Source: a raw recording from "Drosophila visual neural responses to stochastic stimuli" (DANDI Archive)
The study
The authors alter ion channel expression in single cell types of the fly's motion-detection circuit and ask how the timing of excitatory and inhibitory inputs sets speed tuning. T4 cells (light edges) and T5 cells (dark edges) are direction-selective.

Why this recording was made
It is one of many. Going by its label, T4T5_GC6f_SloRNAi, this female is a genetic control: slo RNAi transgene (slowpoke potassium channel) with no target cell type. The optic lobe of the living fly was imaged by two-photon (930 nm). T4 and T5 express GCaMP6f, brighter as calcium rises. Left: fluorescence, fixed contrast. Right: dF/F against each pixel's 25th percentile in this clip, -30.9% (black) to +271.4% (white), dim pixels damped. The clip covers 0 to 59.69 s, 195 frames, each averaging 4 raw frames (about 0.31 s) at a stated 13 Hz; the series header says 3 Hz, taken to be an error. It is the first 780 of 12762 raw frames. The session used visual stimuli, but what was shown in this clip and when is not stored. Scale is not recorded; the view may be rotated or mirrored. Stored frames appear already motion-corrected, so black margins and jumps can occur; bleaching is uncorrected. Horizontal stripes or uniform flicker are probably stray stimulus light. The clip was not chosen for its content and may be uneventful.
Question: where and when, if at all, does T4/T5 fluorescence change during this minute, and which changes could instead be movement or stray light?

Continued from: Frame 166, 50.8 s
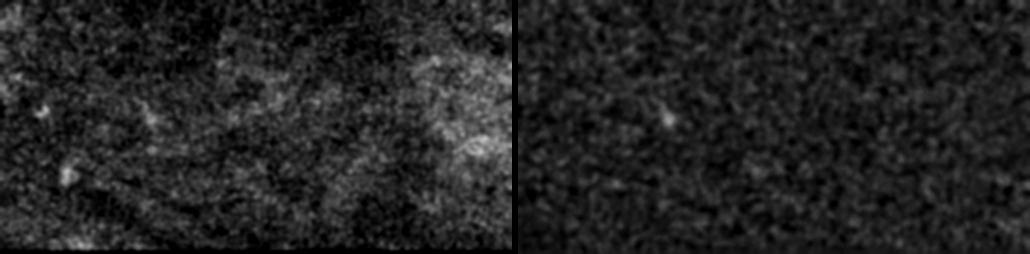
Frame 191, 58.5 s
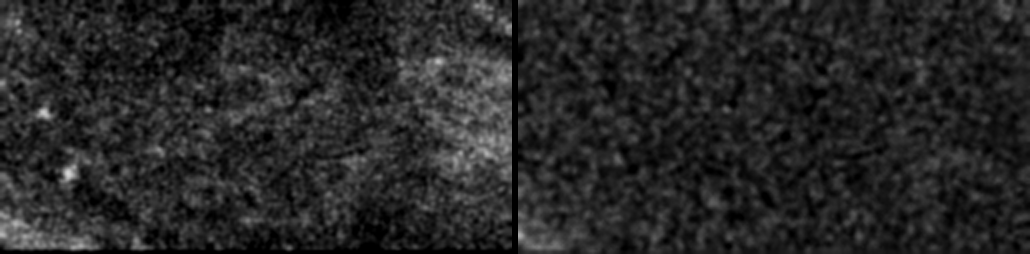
T4/T5 calcium stays close to rest for most of these eight seconds, probably because little effective input reaches the imaged cells. The small stalked point fades at 51.1 s, flickers again at 51.7 s and is gone by 52.0 s; returning in the same place favours one weakly active neurite, though a passing focus change remains possible. Midway between the larger compact spot and the dense flank, a faint, diffuse dF/F patch at 56.0 s is weaker at 57.2 s and absent by 58.5 s, at most a weak drive to a few processes.

The field-wide light is lowest near 54 s and creeps up from about 55 s in dark and labelled tissue alike, probably because the screen is brightening again.

The corner beyond the larger compact spot brightens from 57.2 s, peaks at 57.8–58.2 s and is already fading at 58.5 s. A weaker corner rise at 9.2–9.8 s came about 2 s before the first sweep, as the light was also rising, so the corner may hold processes that respond earlier than the main neuropil. The tissue shifts slightly sideways at 57.8 s, so movement may add to it, but a similar shift at 50 s was not followed by any corner signal. The flank shows no matching change.

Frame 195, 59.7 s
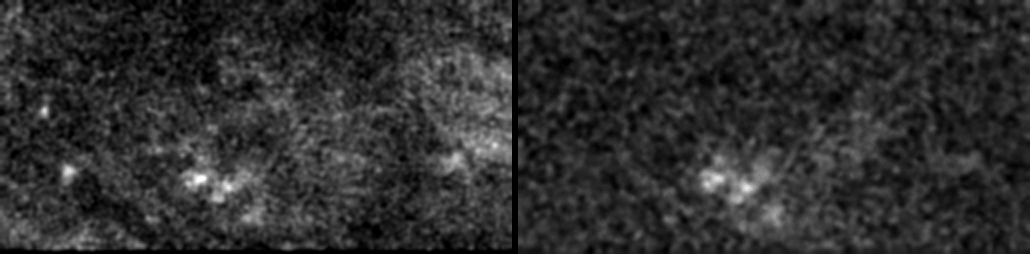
A group of T4/T5 processes becomes strongly active as the clip ends, probably because visual input depolarises many neighbouring cells. Calcium stays near rest through 59.1 s, even as the central branches sharpen, again showing that focus alone can alter them. By 59.4 s several small GCaMP6f points rise between these branches and the deep neuropil border. By 59.7 s a brighter cluster lies closer to the branches and the compact spots, with a diffuse band reaching toward the dense flank. The compact spots keep their positions, so sideways drift does not explain this advance; recruitment of neighbouring neurites is likelier.

The two steps repeat the 11.4 and 11.7 s ones almost site for site: the same deep points lead, then the same cluster and band follow with nearly equal dF/F. Neither site responded strongly in the two sweeps toward the flank. The same columns therefore seem to be driven again in the original direction, probably by a recurring stimulus, and again while the field-wide light is rising.

The larger compact spot dims at 59.4 s and recovers, so focus may contribute a little. A flank-edge patch brightens with only faint dF/F. The corner signal has faded before the cluster appears, as the weaker corner rise did before the first sweep. The clip ends before the sweep can be followed.

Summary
T4 and T5 neurons compare excitatory and inhibitory inputs from neighbouring visual points, so each cell responds best to edges moving one way, light edges for T4 and dark edges for T5 (PMC7069908). Preferred motion depolarises them, admits calcium and brightens GCaMP6f; potassium channels such as Slowpoke help repolarise them. Slowpoke should be intact in this control.

Calcium was mostly near rest, interrupted by brief local rises. A branch end and edge patches lit up at 0.6–3.7 s. Five travelling sweeps then crossed the neuropil. Those at 11.4–13.8 s and 23.4–26.2 s ran from the deep or flank side toward the compact spots and on to the image edge beyond them. Those at 32.6–35.1 s and 44.6–47.7 s ran the opposite way, toward the dense flank. A fifth, from 59.4 s, repeated the first two steps of the first. Sites kept about half their signal after 0.3 s and little after 0.6 s, as expected of brief calcium rises reported by GCaMP6f. Neighbouring columns were probably driven in turn by moving edges.

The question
The movie answers much of this. The best-supported calcium rises are the five sweeps, including the thin lines, which lit in opposite order when direction reversed, and the clusters beyond the smaller spot at 13.2–13.8 and 25.5–26.2 s. The central-branch end at 22.2 and 38.8 s is also probably neural. Three other control flies show sweeps within about 2 s of the same times, each reversing between the second and third, so a shared stimulus is the likely cause even though its log is missing.

One change is probably stray light. The whole field brightens at about 8–13, 32–35 and from 55 s, and darkens at 20–27 and 45–50 s, by 21–25% in the darkest tissue and by a similar absolute amount in labelled tissue. The control flies share this course. It probably follows screen brightness.

Movement is smaller. Margin shifts affect the first 3 s; later, the compact spots flicker and the central branches sharpen and blur at all times, not only in sweeps. The flank's fine texture matches its average equally well in and out of sweeps. Movement could still contribute to the early rises and the 57–58.5 s corner signal. Small focus shifts cannot be excluded.

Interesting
1. Many sites answered one direction only. The deep cluster responded in the three sweeps toward the spots and weakly in the two reverse ones; a neighbouring site did the opposite, tripling only at 34.5 s. This fits cells with opposite preferred directions in a retinotopic array. Confidence is moderate: each sweep was seen two or three times, and the plane may differ slightly. Test with timed edges in known directions, repeated trials and a calcium-independent red marker.

2. Sweeps came about every 11–13 s, the first, third and fifth as screen light rose and the second and fourth as it fell. Light edges driving T4 and dark edges driving T5 would explain this. In all four control flies, both complete light-rise sweeps were stronger than both light-fall ones. Confidence is moderate for the pattern and low for the cause, which could be cell type, plane or contrast. Test by aligning to the stimulus log and imaging T4 and T5 separately.

3. The dense flank barely joined the sweeps, but its deeper part rose over about a second at 33–34 s and faded more slowly than neurites, with a ring that filled by 33.8 s. It may contain cell bodies. Confidence is low; stray light rose at the same time and few structures were resolved. Test with a nuclear marker, a z-stack and simultaneous imaging of somata and neurites.

